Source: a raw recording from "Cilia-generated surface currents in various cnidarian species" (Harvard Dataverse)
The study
The collection films live cnidarians of many groups, usually three specimens or colonies per species, after a concentrated suspension of fluorescent beads was applied, to trace any water movement along the body surface. No treatments or controls are recorded.

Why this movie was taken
It is the record for colony #2 of Alcyonium sp., a soft octocoral (a fleshy colony of eight-tentacled polyps), with 63-75 µm beads. When they were applied is not recorded. Magnified colour video under red fluorescence lighting: beads are bright dots, clumps or clouds, or discs when out of focus; tissue and background tints depend on lighting, and neither a tissue stain nor a cilia label is recorded. Single view, orientation unknown. The excerpt, chosen for a steady view, has 300 frames 0.1001 s apart, 56.0 to 85.9 s of a 94 s video (one frame in 3 kept, shrunk 2.25x). µm/pixel is unknown, and glow makes beads look larger. Beads can also move by sinking, leftover flow or the animal's own movements, and can stick in mucus; whole-view shifts and focus or brightness changes can come from the camera or operator.

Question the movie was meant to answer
Do beads move along the colony surface, and if so where, in what direction and how steadily?

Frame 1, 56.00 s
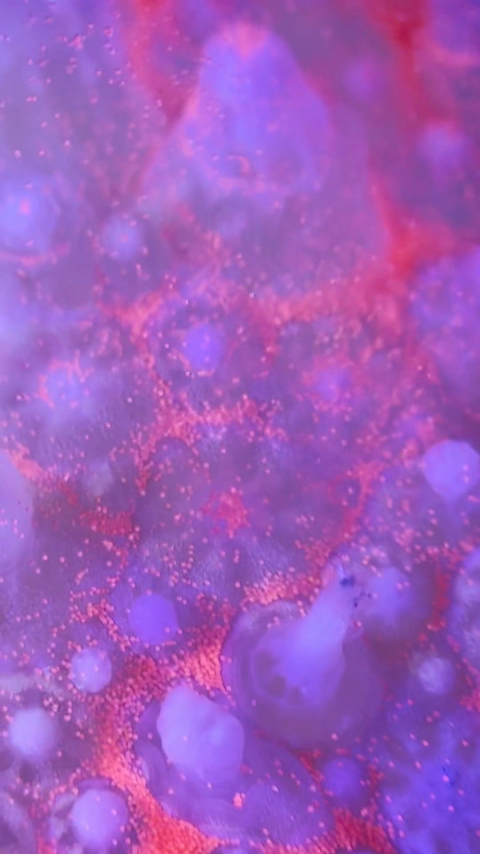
This is the living surface of a soft coral colony: many polyps joined by coenenchyme, a fleshy tissue of jelly-like mesoglea, usually stiffened by sclerites, under a thin epidermis. In octocorals generally, polyps expand by filling with water and withdraw by muscle contraction. Flagellated cells in the pharynx and on the mesenteries circulate water internally, and surface cilia in many anthozoans move mucus and particles. The beads test whether this colony's outer surface carries such transport. At 63-75 µm they dwarf any single cilium, so moving them would take many cilia acting together, either directly or through a water or mucus layer.

Most polyps appear contracted, since rounded mounds and pale knobs fill the view and I see no open tentacle crown. One pale column leans out of a broad translucent base near a neighbouring knob, probably a partly extended polyp. Beads are packed in the grooves between mounds and scattered more thinly over their flanks, with small clusters on some summits, perhaps at closed polyp openings. Settling under gravity, mucus trapping or earlier ciliary transport could each have filled the grooves. A single frame cannot separate these, so the test is whether beads now travel relative to the tissue beneath them.

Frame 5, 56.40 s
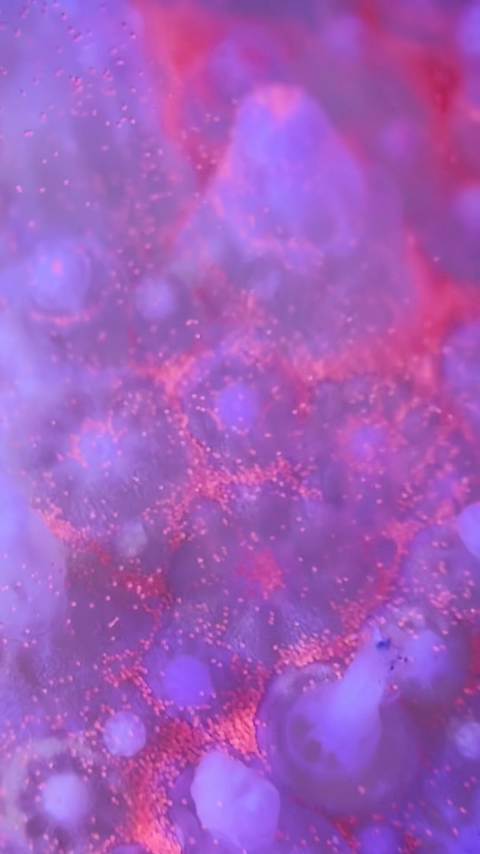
The colony is holding its posture, and its surface shows no resolvable bead transport over this 0.4 s. Polyps, grooves and packed beads all shift together by nearly the same amount, mostly between 56.2 and 56.4 s. Separate polyps contracting would change their spacing or shape, so this is almost certainly the camera or the whole specimen being moved. The leaning column keeps its angle and length, with no sign of muscle shortening or water-driven extension.

Relative to the tissue, the beads filling the grooves and the cluster at the centre of a radially pleated mound, probably a withdrawn polyp's closed opening, stay in place. They may be resting in hollows or held by mucus; slow ciliary transport could still be too small to detect in this time. A few isolated beads appear over the leaning polyp's broad base in some frames but not others, so they may be drifting in the water above. That would report water motion, not necessarily ciliary activity.

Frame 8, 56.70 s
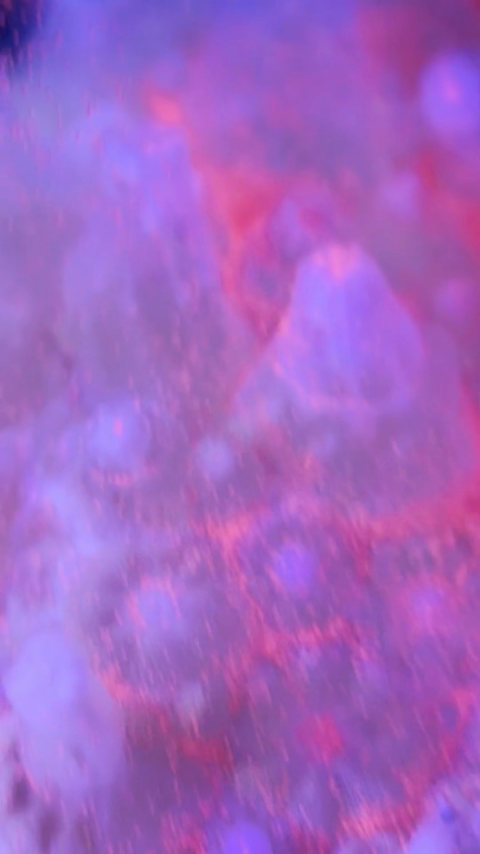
The colony still holds its contracted posture, and nothing in this interval shows its surface carrying beads. After 56.5 s the whole field sweeps across the view. The tall conical mound, the rounded polyp mounds, the grooves and the bead-filled centre of the pleated mound all travel nearly the same distance and keep their spacing. Muscle contraction would pull separate polyps toward their own bases rather than move them in parallel, so the camera or specimen was moved. The beads' parallel streaks are blur from that movement, not ciliary flow.

The bead rims around the mounds and the cap on the cone's tip keep their layout. If the specimen itself was shifted, that would suggest they are held by mucus or lie in sheltered near-surface water; if only the camera moved, it says nothing about attachment. Slow transport cannot be judged through this blur. A newly exposed knob also carries beads at its summit, fitting the idea, still a guess, that they collect at closed polyp openings.

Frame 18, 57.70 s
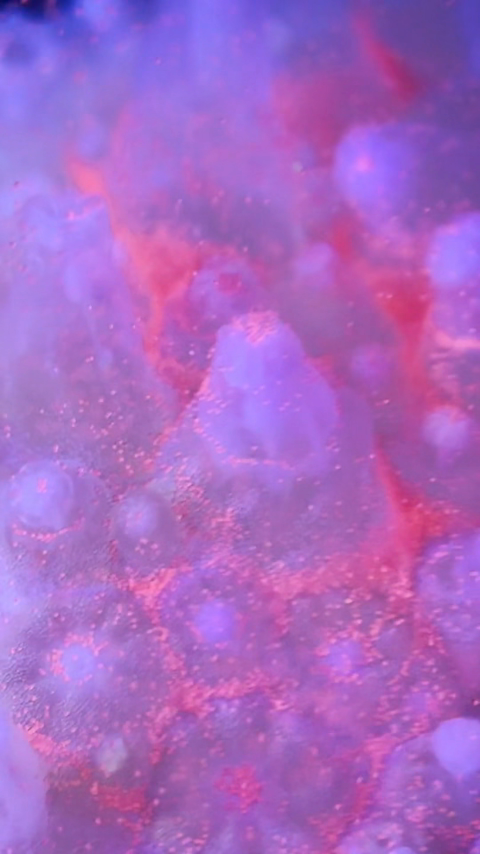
The colony keeps its polyps withdrawn, and I see no bead transport that can be told apart from the continuing shift of the whole view. The conical polyp, the ringed mounds and the knobs beyond them drift the same way, with the upper structures travelling somewhat farther. That smooth gradient fits a changed viewing angle or parallax better than contraction, since each polyp keeps its outline and none shortens on its own.

The clearer view strengthens the idea that beads collect at closed polyp openings. The cone's bead cap resolves into wedges converging on its tip, probably lying in folds between infolded tentacles or lobes of the contracted rim. Beads also ring some mound summits and mark the centre of the pleated mound. Folds and mucus could hold them without ciliary action.

Beads briefly visible against the dark gap beyond the colony are probably suspended, so some loose beads remain. Their streaks change direction with the view's motion and reveal no current.

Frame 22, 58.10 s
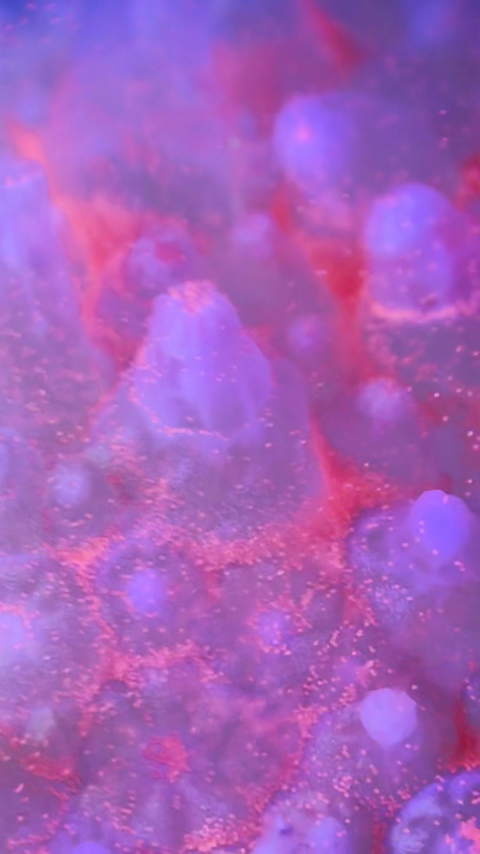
The colony keeps its polyps withdrawn, and its surface still shows no bead transport. Between 57.9 and 58.0 s the view nearly stops, giving a brief cleaner test: the beads in the grooves, on the cone's tip and around the mounds keep their places on the tissue. The following streaks return with the view's motion, so they do not indicate flow. A tenth of a second excludes only fast transport, not slow ciliary creep.

The sharper moment shows where beads lodge on a polyp. A beaded line circles the cone where its pleated, translucent wall meets the broader mound, and a thicker band lies under a rounded knob nearby. These are probably the junctions between the retractable upper polyp and the firmer tissue it withdraws into; such a ledge could catch sinking beads or mucus without cilia.

A few sharp beads in front of the blurred knobs shift differently from the tissue behind. They are probably suspended, but parallax prevents reading a current from them.

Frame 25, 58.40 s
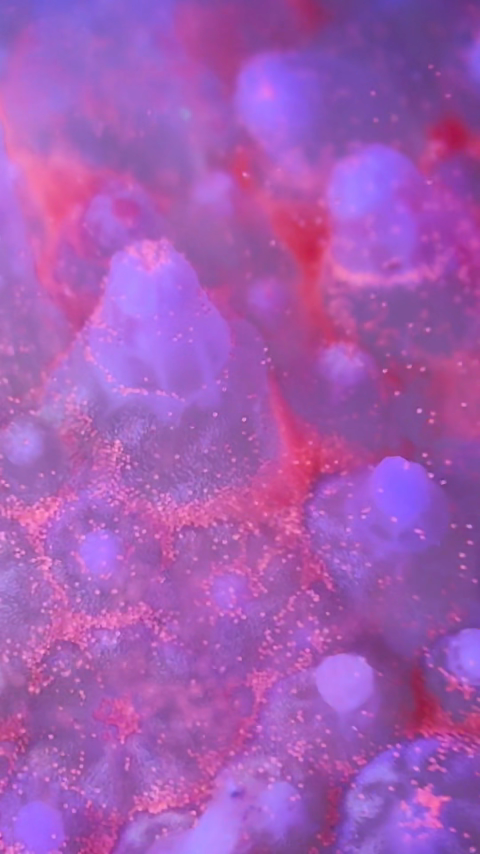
The colony keeps its polyps withdrawn, and its surface still shows no bead transport. The view continues to slide, then slows and sharpens by 58.4 s. The cone, smooth knobs and pleated mound keep their shapes and nearly the same spacing, so no polyp is visibly contracting or extending.

As the streaks shorten to separate dots, beads in the grooves and along the cone's ledge keep their arrangement. The more telling beads are the few over the rounded knobs: they hold nearly the same places against the knobs from 58.2 to 58.4 s. If they touch the tissue, adhesion or mucus probably holds them, since a smooth dome offers little shelter; if they hang just in front, the water there is nearly still. Either reading argues against fast surface flow here, but not slow ciliary creep.

The sharper flanks also show fine, pale graininess below the smooth upper polyps. It is probably sclerites stiffening the coenenchyme, which would fit a firm mound around a soft retractable polyp.

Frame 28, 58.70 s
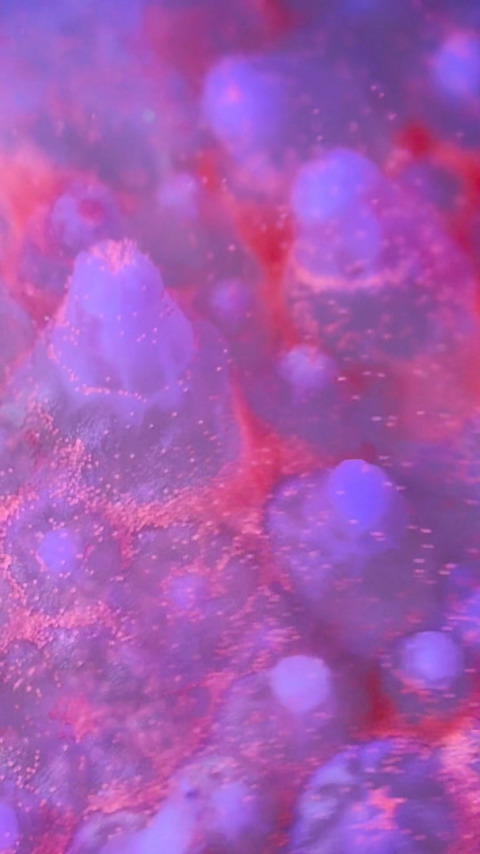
The colony keeps its polyps withdrawn, and its surface still shows no bead transport. The cone, smooth knobs and mounds slide almost in parallel, with a slight bob upward and back, and none shortens or extends. The bead streaks follow this whole-view motion.

The beads beside the rounded polyp offer a small test. Between 58.4 and 58.6 s some seem to sink slightly relative to its knob, but by 58.7 s that offset has largely reversed, along with the bob. A sinking bead or steady ciliary stream should not reverse on cue, so parallax between beads and tissue is the likelier cause; slow creep remains untested.

A foreground mound keeps a star-shaped bead clump at its summit. Its arms probably lie in folds around a closed polyp opening, repeating the cone's pattern on another polyp. Such folds could hold beads passively, so the clump does not show ciliary gathering.

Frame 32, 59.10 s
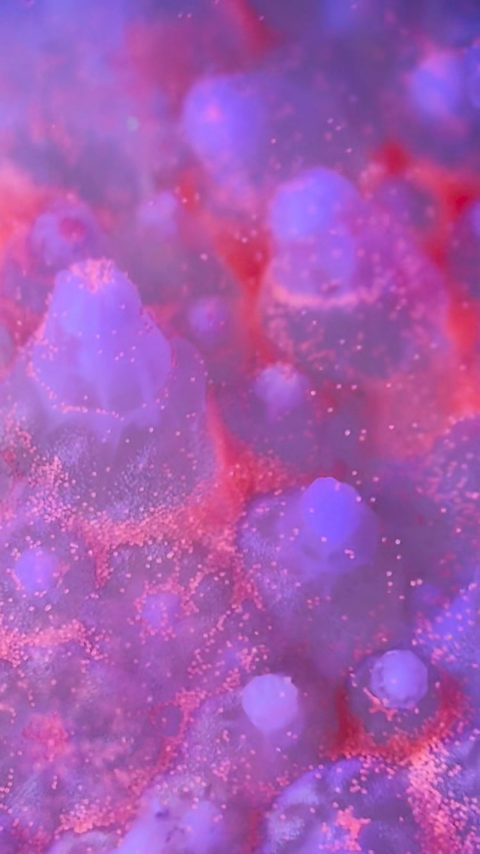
The colony keeps its polyps withdrawn, and a steadier stretch now gives the rounded polyp a better test for surface transport. From 58.8 s the beads are mostly sharp, and several over its smooth knob and the translucent tissue just below hold nearly the same places while the polyp shifts with the whole view. They are probably stuck, or in nearly still water beside the epidermis, so fast ciliary flow there is unlikely. Beads off the polyp's side end close to their earlier offset from it, showing no sustained stream. Slow creep over 0.4 s remains possible.

A neighbouring knob now shows a faceted, lobed edge above a darker collar, probably infolded tentacles or the contracted polyp rim. At its base, a short bead-lined strand and a branched clump persist after the motion blur clears. They are probably beads bound in mucus or wedged in folds, which supports passive retention but does not reveal how they arrived.

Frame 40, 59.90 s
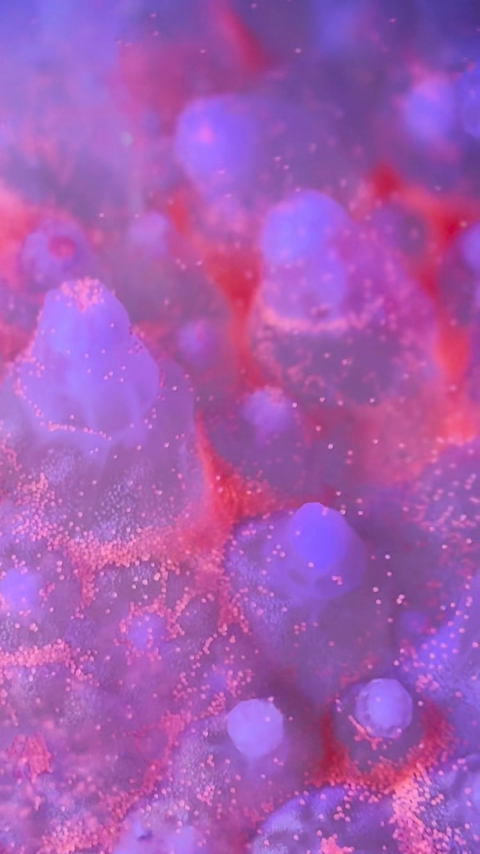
The colony keeps its polyps withdrawn, and beads on its epidermis show no resolvable transport over 0.8 s, the longest comparison yet. The mounds and knobs keep their shapes while the view shifts, with brief blur at 59.5 and 59.8 s. Once it sharpens, the small bead group on the rounded polyp's translucent flank keeps its place below the knob, probably stuck or resting there. Slow creep remains possible.

Beads just off the same polyp's side behave differently: they end one to two bead widths nearer the level of its tip, mostly after 59.6 s. Parallax from the bobbing view could produce such an offset, but a weak drift through the water is now as likely, so they cannot be counted as stationary.

The branched strand beneath the lobed knob keeps its place and form, supporting retention by mucus or folds rather than loose settling in open water.

Below the rounded polyp's smooth knob, darker oval patches persist within the translucent tissue. They may be internal chambers seen between mesenteries, or folds of the withdrawn body wall, but their stable shape gives no sign of polyp inflation or contraction.

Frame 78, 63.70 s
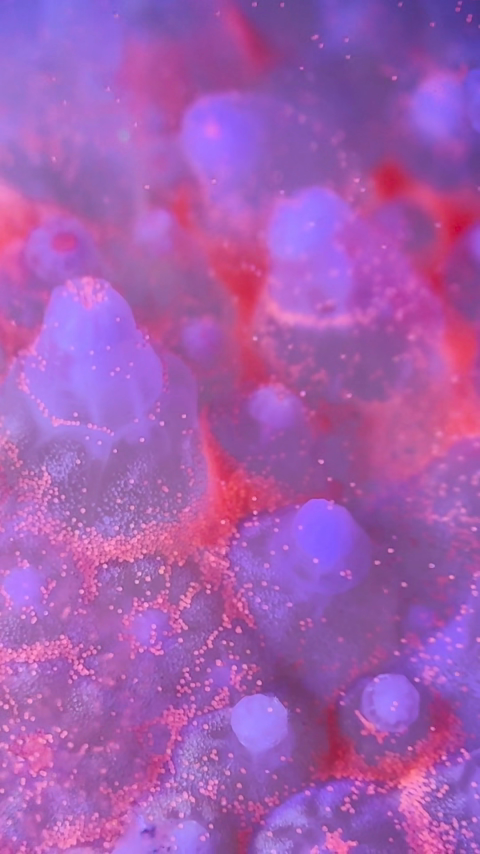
The colony keeps its polyps withdrawn while the water around it streams, the first motion here that the view's shift cannot explain. Beads in front of the more distant polyps pass in a broad sheet, from the tall polyp's side across the distant polyp and away, at roughly 8 bead widths per second. Soft-focus beads over the near foreground mounds move obliquely toward the cone at about half that rate. Beads just off the rounded polyp drift the way its tip points, more slowly and mostly before about 62 s.

Neighbouring beads share long, smooth paths while the tissue beneath stays put, so these are currents rather than parallax. They run over and between polyps instead of following one polyp's contour, which fits water left moving by handling; ciliary pumping could contribute but nothing marks it as the source.

On the rounded polyp's flank, a small bead group keeps its place to within a bead width, and a single bead nearby does not move at all. The branched strand and the beaded ledges also hold. The epidermis therefore shows no clear transport over 3.8 s, although creep below about a fifth of a bead width per second could be hidden.

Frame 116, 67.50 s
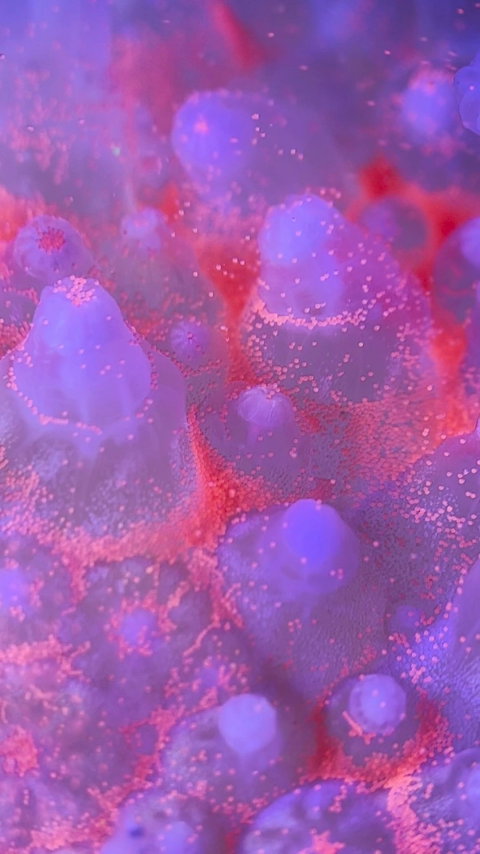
The colony keeps its polyps withdrawn while the same two currents continue past it, more slowly than before. Beads in front of the distant polyps still stream past at about 4 bead widths per second, roughly half their earlier rate, and those over the near mounds at about 2. Keeping their course while slowing fits water losing momentum after handling. Beads beside the rounded polyp fade from view as focus moves deeper, so whether their own drift continued is unclear.

The view shifts little, which makes this a better test of the epidermis. The strand beneath the lobed knob stays put. The bead group on the rounded polyp's flank moves outward from the knob by only about half a bead width, too little to interpret yet, while a bead beside it stays fixed.

The deeper focus reveals the same retention pattern on more polyps. Two small mounds behind and beside the cone show beads in radiating grooves at a common centre, and another knob has a pleated, bead-capped summit. These are probably closed openings ringed by infolded tentacles or lobes. Repetition across polyps points to contraction creating bead traps, although earlier ciliary delivery remains possible.

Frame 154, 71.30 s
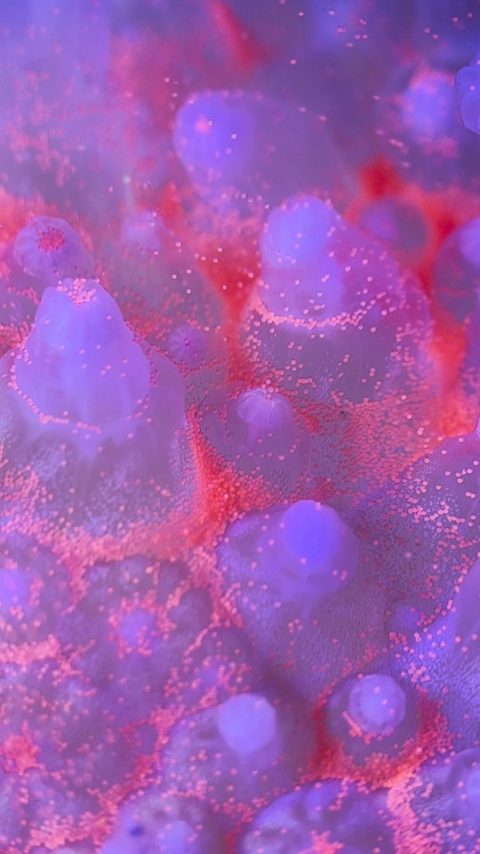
The colony is not quite still: one of its polyps begins a slow change, and a few beads creep on its surface while currents pass above. The tall polyp's knob moves toward its base by about half a bead width in 3.8 s, while the foreground knobs shift far less. Gradual muscle shortening, loss of internal water or a slight tilt would each look like this.

On the rounded polyp's flank, the small bead group now separates and edges outward from the knob by up to one bead width, whereas a bead just above it stays fixed. The tissue texture below them does not move with them, so this is slow bead movement against the epidermis. Rolling down the flank, near-surface water or weak ciliary transport could cause it. The bead ring around a small central knob and the curved strand beside it keep their layout.

The beads crossing the distant polyp's knob belong to the broad stream running from the tall polyp's side; some curve into the gap below it, as water does around an obstacle. The bead cluster on that knob's summit stays put. Soft-focus beads over the near mounds keep moving toward the cone at about 2 bead widths per second.

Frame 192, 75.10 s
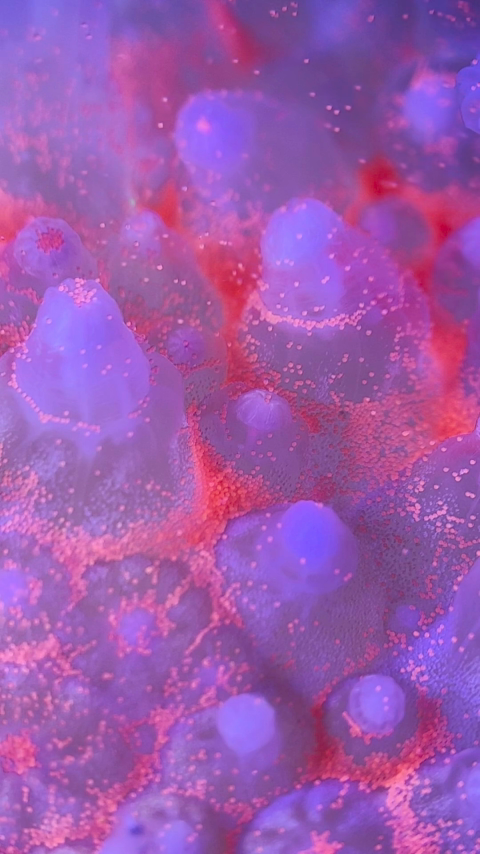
The colony keeps its polyps withdrawn, but slow movement continues on its surface beneath the currents. The tall polyp's knob has now moved toward its base by nearly one bead width since 67.5 s, its middle by less and its lower flank hardly at all. Such a gradient suggests slow shortening or tilting of this polyp, since the foreground knobs show only a small shared drift.

Beads on the rounded polyp's flank creep farther outward from the knob, about half to one bead width in 3.8 s, while the bead above them stays fixed. Other beads creep on the tall polyp's flanks and in the foreground, in directions that differ from place to place. Rolling, local water or weak cilia could drive this; the lack of a shared direction argues against one organised surface stream. The bead ring around the small central knob and the curved strand keep their layout, so folds or mucus probably hold them.

The water streams persist. Soft-focus beads over the near mounds still head toward the cone, now at only about 1 bead width per second, and those before the distant polyps pass at 3 to 4. The near stream is decaying, as leftover motion would; the far one is steadier, so some other driver remains possible.

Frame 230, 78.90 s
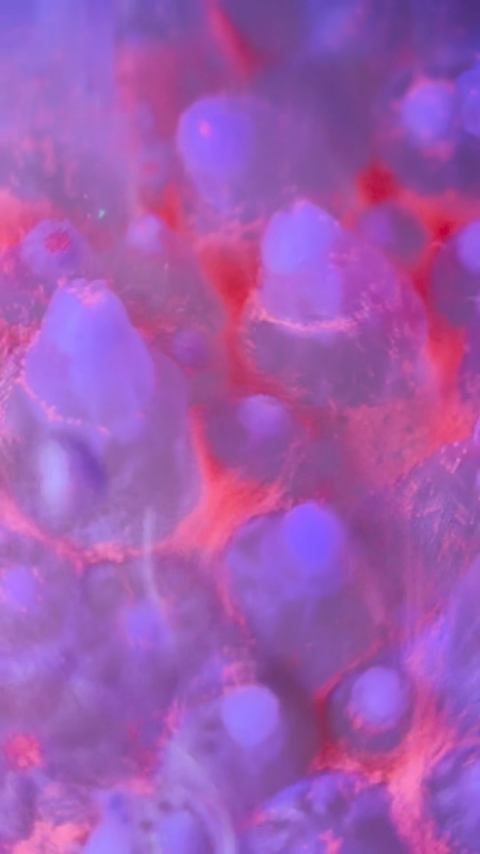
The colony is abruptly disturbed after about 77.2 s, probably from outside rather than by its cilia, and its near mounds begin to lose their beads. Until then the currents above it continue, the beads on the rounded polyp's flank creep a little farther outward, and the short strand beneath the lobed knob keeps its place. Jolts at about 77.5 and 78.6 s smear the beads and bob the view, and the layout largely survives the first one.

From 78.6 to 78.9 s the beads over the nearest mounds streak away. The ring around the small central knob is gone and the pleated mound is already largely bare, while the grooves beside the lobed knob, the ledges and the gaps between farther polyps keep their load. Streaks in separate grooves point different ways, which camera shake alone fits poorly. A bright oval on the cone's flank and pale curved wisps suggest a bubble or a pulse of water, perhaps from the operator. Nothing shows the polyps producing it.

The quick loss of the ring suggests those beads were only resting or weakly held. No polyp visibly contracts further.

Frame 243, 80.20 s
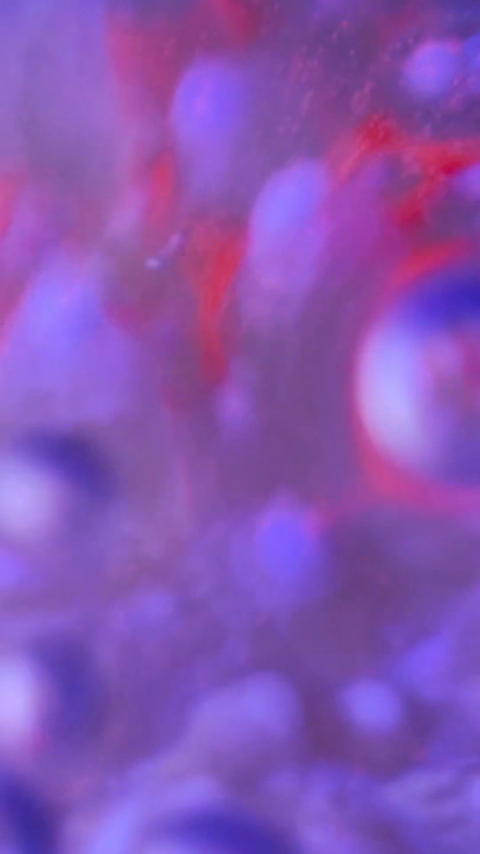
The colony is being flushed by a bubble-laden pulse of water, almost certainly from the operator, and most of its bead load comes off in sequence. Round, highlighted bodies that jump between positions within tenths of a second support the earlier bubble reading. No polyp movement could drive flow this fast.

The near mounds are almost clear by 79.1 s, when beads still pack the groove and ring around the lobed knob. Those thin sharply by 79.3 s and are largely gone by 79.5 s. The dense groove between the cone and the rounded polyp empties from about 79.0 to 80.0 s, and the beaded line on the tall polyp fades. The gaps between the farther polyps do not thin, probably because they are sheltered. This near-to-far order fits water arriving from the foreground.

Such easy removal weakens my mucus explanation: many beads were probably just resting in hollows, at most weakly held. The knobs look stretched or tilted by 80.2 s, but flow bending them, motion blur or refraction could explain that as well as muscle. I see no clear contraction.

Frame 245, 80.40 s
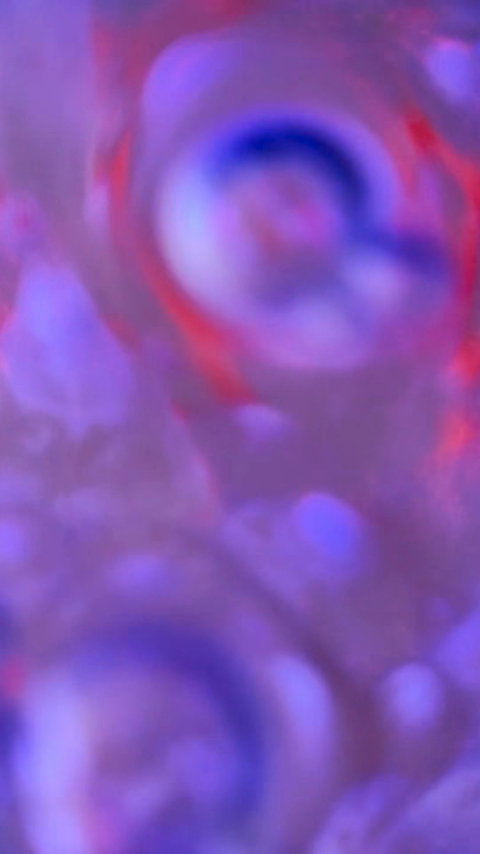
The colony is still being flushed, and its polyps look passive under the flow: the bubbles and beads move, while no knob withdraws visibly. A large bubble sweeps across the farther polyps within 0.2 s, bending the outline of the one behind it. That is refraction, not muscle. In the brief sharper moment at 80.3 s the foreground knobs are round again, so blur or refraction explains the stretching I noted at 80.2 s better than contraction does.

That moment also shows how thoroughly the surface was cleared. The foreground mounds and smooth knobs are nearly bare, apart from a small clump, and the conical polyp's lobed lower margin has lost most of its beads, with a few near its tip. Many beads now hang as dots and short streaks in the water near the distant knob, probably resuspended from the colony. The gaps between the farther polyps remain packed, which fits shelter from the flow. None of this movement can be credited to cilia.

